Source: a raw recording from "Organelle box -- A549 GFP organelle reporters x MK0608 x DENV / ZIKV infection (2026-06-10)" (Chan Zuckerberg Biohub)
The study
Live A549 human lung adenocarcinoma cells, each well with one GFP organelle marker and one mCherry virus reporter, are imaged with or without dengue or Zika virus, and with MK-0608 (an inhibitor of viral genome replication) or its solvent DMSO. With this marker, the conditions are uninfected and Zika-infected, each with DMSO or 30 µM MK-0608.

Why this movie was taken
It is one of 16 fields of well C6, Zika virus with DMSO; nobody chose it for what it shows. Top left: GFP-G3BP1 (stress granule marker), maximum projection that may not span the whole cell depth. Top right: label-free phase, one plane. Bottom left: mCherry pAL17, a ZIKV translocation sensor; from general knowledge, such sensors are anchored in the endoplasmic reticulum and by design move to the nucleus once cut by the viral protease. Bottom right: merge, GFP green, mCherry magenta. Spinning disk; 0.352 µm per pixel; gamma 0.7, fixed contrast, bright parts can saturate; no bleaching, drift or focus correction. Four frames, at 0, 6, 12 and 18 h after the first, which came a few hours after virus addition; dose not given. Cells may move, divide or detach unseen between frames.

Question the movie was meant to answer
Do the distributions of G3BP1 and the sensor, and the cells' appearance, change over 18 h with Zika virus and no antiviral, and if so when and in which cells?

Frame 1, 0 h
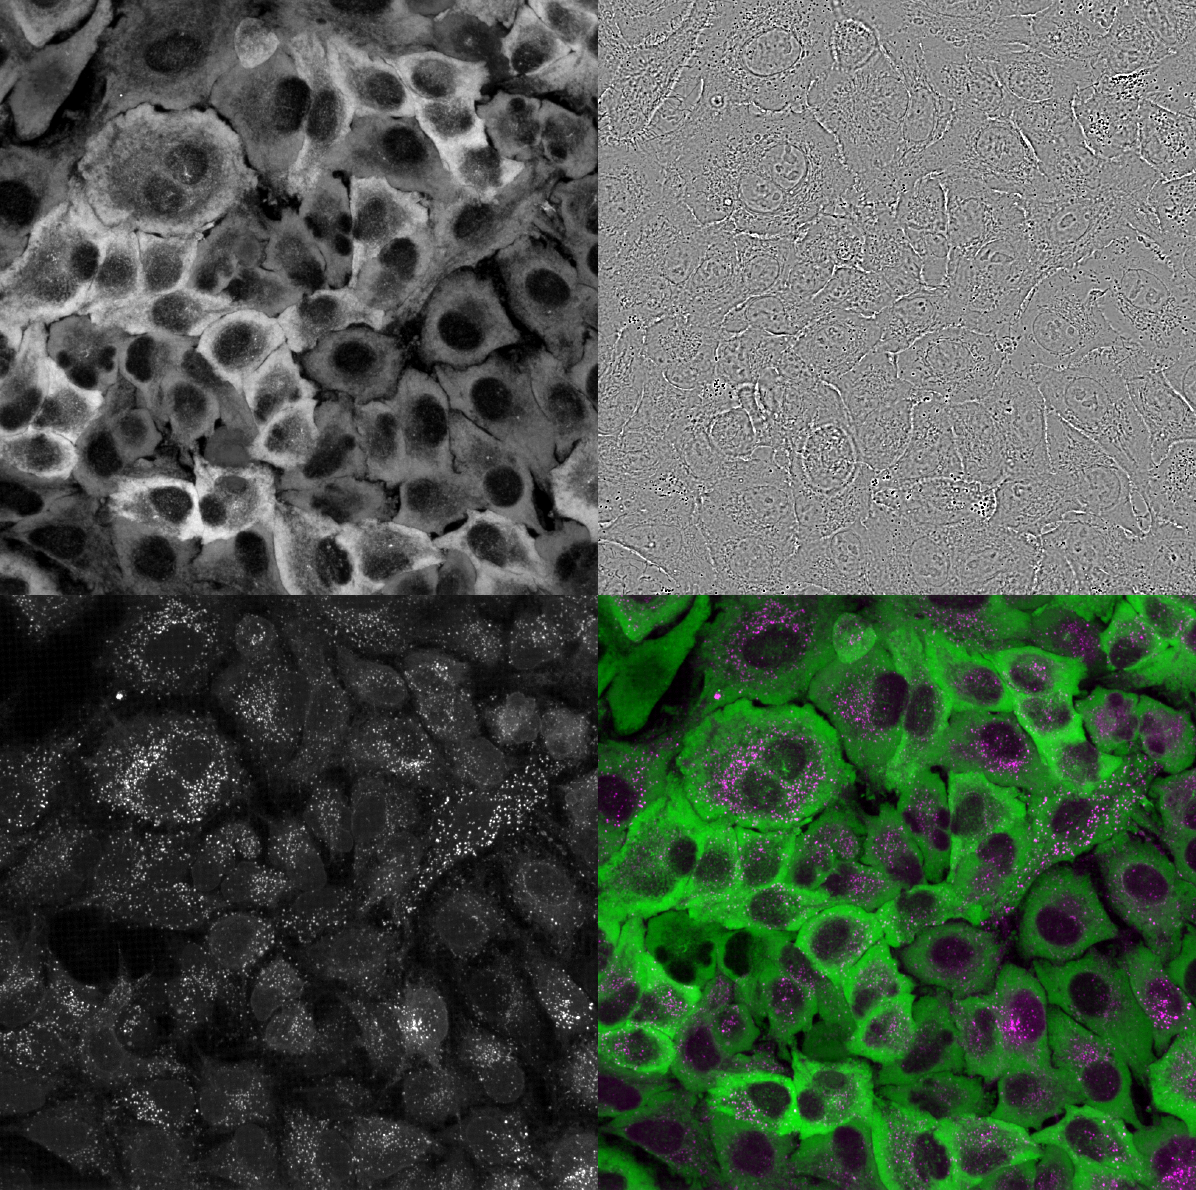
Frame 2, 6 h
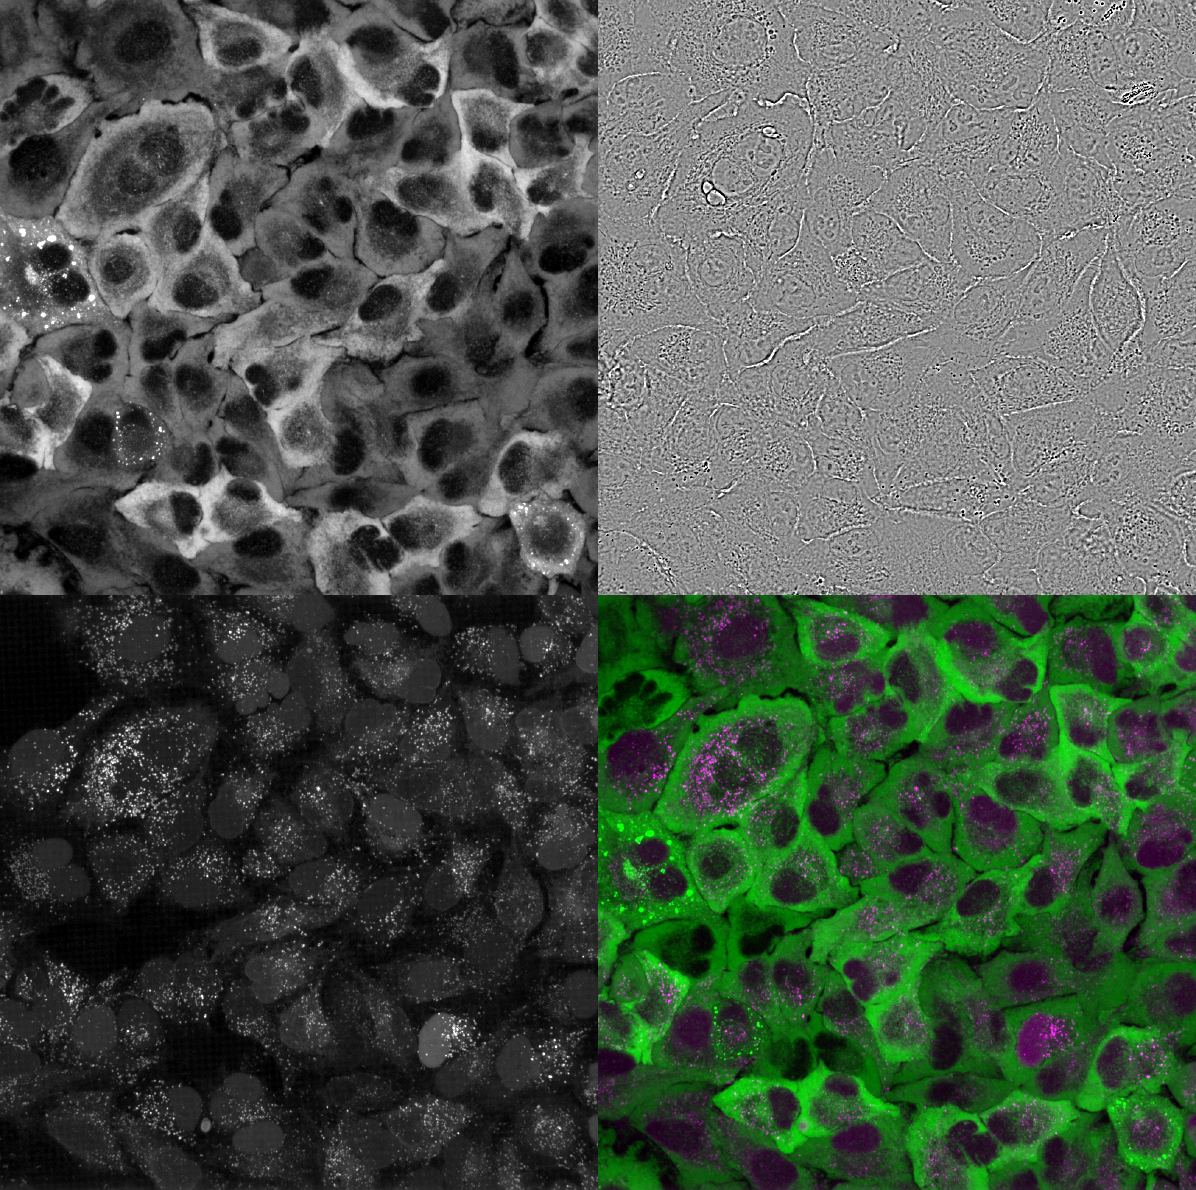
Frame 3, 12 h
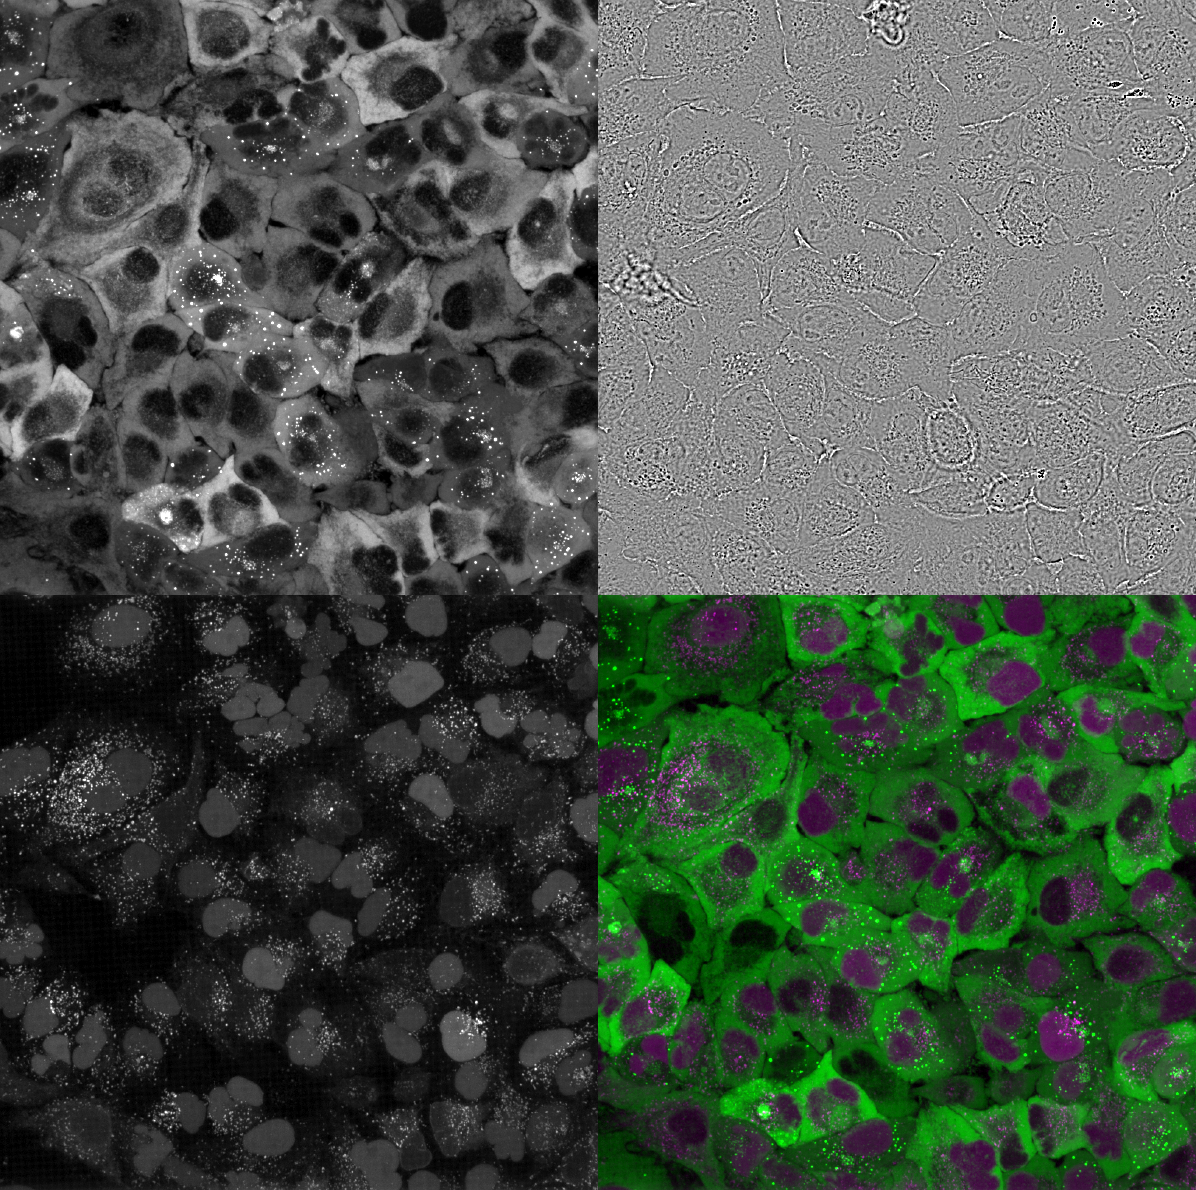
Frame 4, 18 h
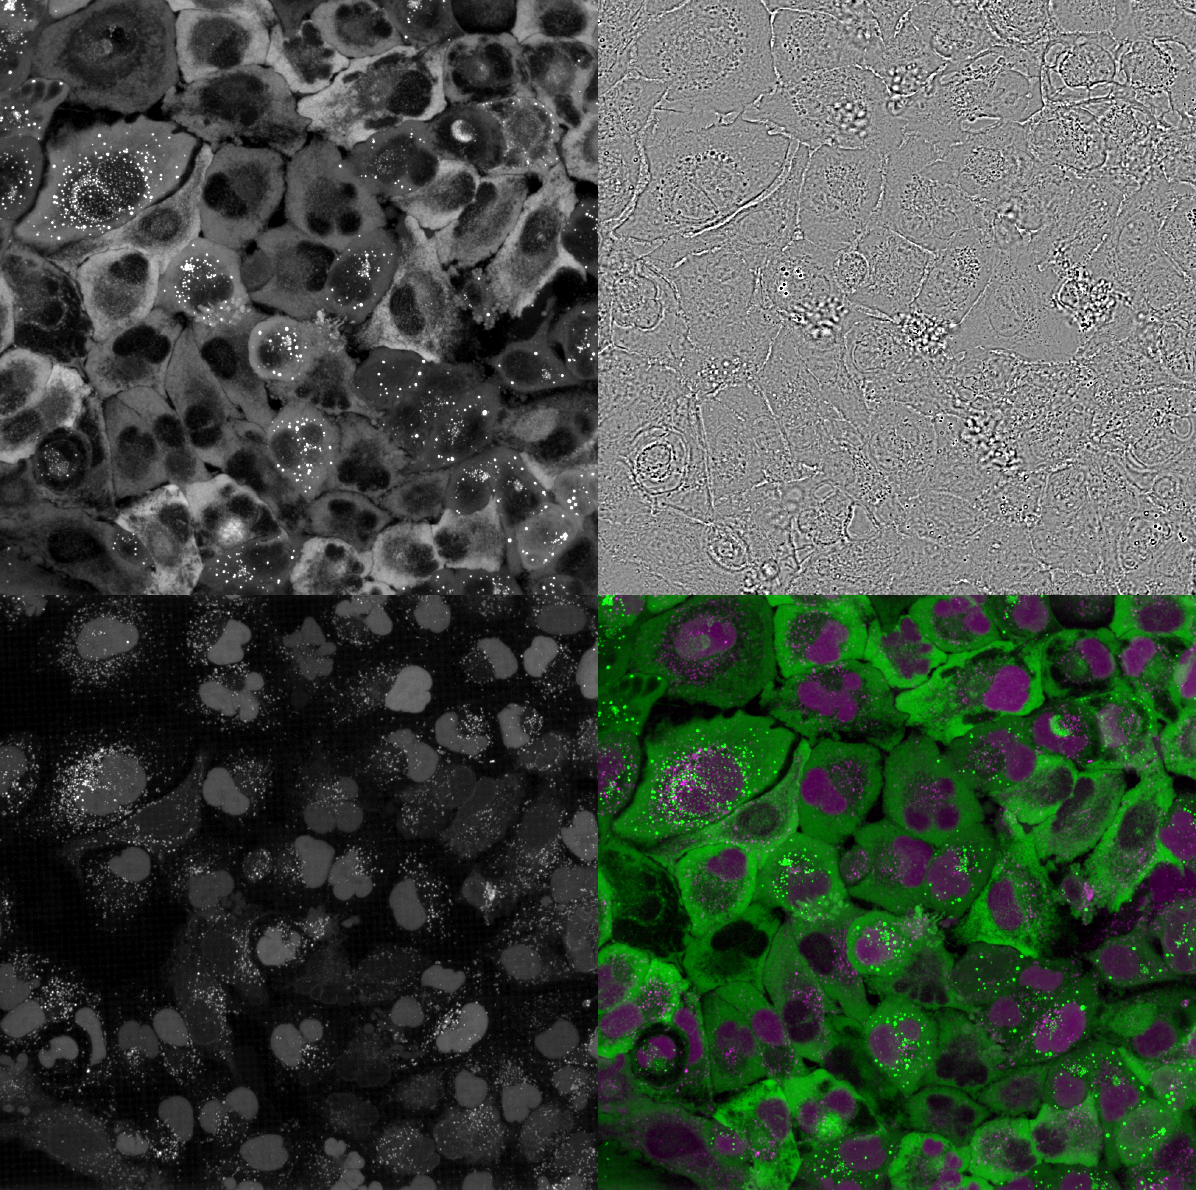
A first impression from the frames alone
Infected cells hold G3BP1 in a second, juxtanuclear body (cluster, disc or ring) distinct from scattered granules. Frames: at 12 and 18 h many cells carry a compact G3BP1 cluster, disc or ring at the nuclear edge together with scattered round granules, and occasionally without them. None is evident at 0 h. The notes report only small specks there in uninfected cells. Known: Zika builds a ring-shaped replication compartment around the centrosome in other cells, and G3BP1 colocalises with double-stranded RNA there. Inference: the body may be G3BP1 drawn to the replication compartment, so one reporter would show both viral co-option and host stress. Alternatives are granules carried to the centrosome, an aggresome, or overlap of granules in the projection.

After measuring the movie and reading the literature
Zika-infected cells gather a stress-granule protein beside the nucleus
In one well of lung cells given Zika virus, the stress-granule protein G3BP1 gathered beside the nucleus, as a dense granule cluster (47 image patches) or less often a smooth 4-7 micrometre body (11 patches), with none accepted among 64 patches from one drug-treated and two uninfected fields; what the body is was not tested.

What the juxtanuclear body is was not tested: there is no dsRNA, NS3, ER or centrosome label, no z-stack, and too few drug-treated cells with granules. What is seen is that, in one Zika-infected A549 well, G3BP1 gathers beside the nucleus by 12 and 18 h, in addition to scattered granules.

Of detector patches rated with labels hidden, 58 of 216 from three Zika fields were accepted and 0 of 64 from one Zika plus MK-0608 field and two uninfected fields. Forty-seven are granule clusters with a dense centre; only 11 are smooth discs, rings or crescents, eight of them in one field and none in C6_11. None was accepted at 0 h, two clusters at 6 h. Strict automatic counts rise from 0-1 per Zika field at 0 h to 9-18 at 12 h and 11-24 at 18 h, against 0-3 in control frames; at a looser threshold controls reach 8. Patches are not cells, the rater had seen the movies, and fields of one well are not replicates.

The smooth bodies are 4-7 µm wide and barely saturated, and mCherry does not copy them in 9 of 11. The maximum projection could still stack granules into false clusters, and the reduced image size could blur fine dots into a disc; one body resolves into fine dots 6 h later.

Place, shape and timing fit the toroidal or spherical Zika compartment known in other cells, and G3BP1 has been found with dsRNA in Zika-infected Huh7 cells. Seven granule cells in the MK-0608 field show no dense centre, which would fit dependence on replication. Evidence against: two of those seven bunch granules around or beside the nucleus, the punctum-centred density there also exceeds random on one to two peaks, two of 11 smooth-body cells lack raised nuclear sensor, and an A549 study found no G3BP1 enrichment in Zika replication organelles. Granules gathering at the centrosome may explain many clusters, and late damage some bright bodies in rounded cells.

The record reports nothing on this. Recruitment of G3BP1 to Zika replication sites is in print (PMC6613768); what is left as new is the live A549 time course with bodies or clusters beside separate granules. Staining for dsRNA, NS3, pericentrin and p62, z-stacks, and scoring all 16 MK-0608 fields would settle it.

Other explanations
1. Ordinary granules, or fine granules too small to resolve, gathered around the centrosome or the edge of the compartment (about 28% as the whole story; likely for many clusters). For: 47 of 58 accepted patches are granular; a compact body at (380,155) at 12 h is a patch of fine dots at 18 h; granule density rises near mCherry-punctum peaks in most C6 frames (1.39 vs 0.57; 1.13 vs 0.54; weak in C6_3, 0.77 vs 0.55 and 0.66 vs 0.53). Against: some smooth unsaturated bodies have almost no granules around them.
2. Aggresome, dying-cell condensation or other late damage (about 15%). For: some bright bodies sit in rounded cells with dark perinuclear cytoplasm, and two body cells look lost or changed 6 h later (C6_14 (500,110) and (15,330)). Against: others appear to keep the body from 12 to 18 h; viability was not measured.
3. Projection, saturation, bleed-through or cytoplasm between nuclear lobes (about 5% for the smooth bodies, more for clusters). The GFP is a maximum projection reduced in size: it can pile granules from different heights into a false cluster and can make something above the nucleus look beside it. It should do so in MK-0608 cells too, but only 7 were available. It does not readily make a smooth disc, yet unresolved dots could look smooth. Saturation and bleed-through were measured and are small.
4. The small juxtanuclear specks of uninfected cells enlarged by infection (about 2%): far smaller, but possibly the same place.

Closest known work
Nearest, opened: PMC6613768. Zika in Huh7, fixed at 1 day; G3BP1 diffuse in mock cells, strongly co-localised with dsRNA and with envelope, co-purified with replication complexes; stress granules (TIA-1) in about 10% of cells. Same: G3BP1 redistributes in infected cells. Left as new: a live A549 time course with compact bodies or clusters beside separate granules, and a comparison with MK-0608. Captions of its Figs 5A and 6 suggest the nearest picture (not viewed).
PMC10830107 (opened): Zika in A549; stress granules in 10% at 24 h; G3BP1 not enriched in viral replication organelles (Fig 6). Contrary on the main point; antibody and smFISH, partly RNase L-knockout cells.
PMC8699624 (opened): toroidal Zika compartment around the centrosome, concave nucleus, 23% at 12 h and 79% at 24 h; no G3BP1 in the passages read.
PMC10754076 (opened): live perinuclear main replication compartments in HeLa, 50-300 µm2, rising from 16 h. The bodies here (about 13-43 µm2) are smaller, so at most a part of such a compartment.
PMC13517270 (opened): NS3 drives a similar spherical compartment; no G3BP hit. It also says only the MR766 strain consistently made the toroid; the strain here is unknown.
PMC5531678 (opened): Zika gathers TIAR perinuclearly with viral RNA; cites Japanese encephalitis virus sequestering G3BP1 in the perinuclear region.
PMC11962251 (opened): review, flaviviruses recruit G3BP1 to replication sites.
PMC5533921 (Hou 2017, A549): could not be opened.

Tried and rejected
First detector (90th-percentile annulus) was dominated by bright cell edges in all conditions; replaced by a sector test plus label-hidden rating. Eight faint smooth patches were left out because they occur in C6 (6, one at 0 h), uninfected DMSO (1) and MK-0608 (1) alike. Near versus far granules in 46 clusters: near ones measured larger (7.0 vs 4.2 px) and brighter (0.57 vs 0.38; Wilcoxon p about 5e-5 or less), but centres were chosen for brightness and merged granules inflate size, so this shows no second population. mCherry-punctum-centred density is weak in C6_3 and rests on 1-2 peaks in MK-0608, where it leans against the reading. Phase showed nothing specific. mCherry percentiles barely separated conditions, though the pictures do.

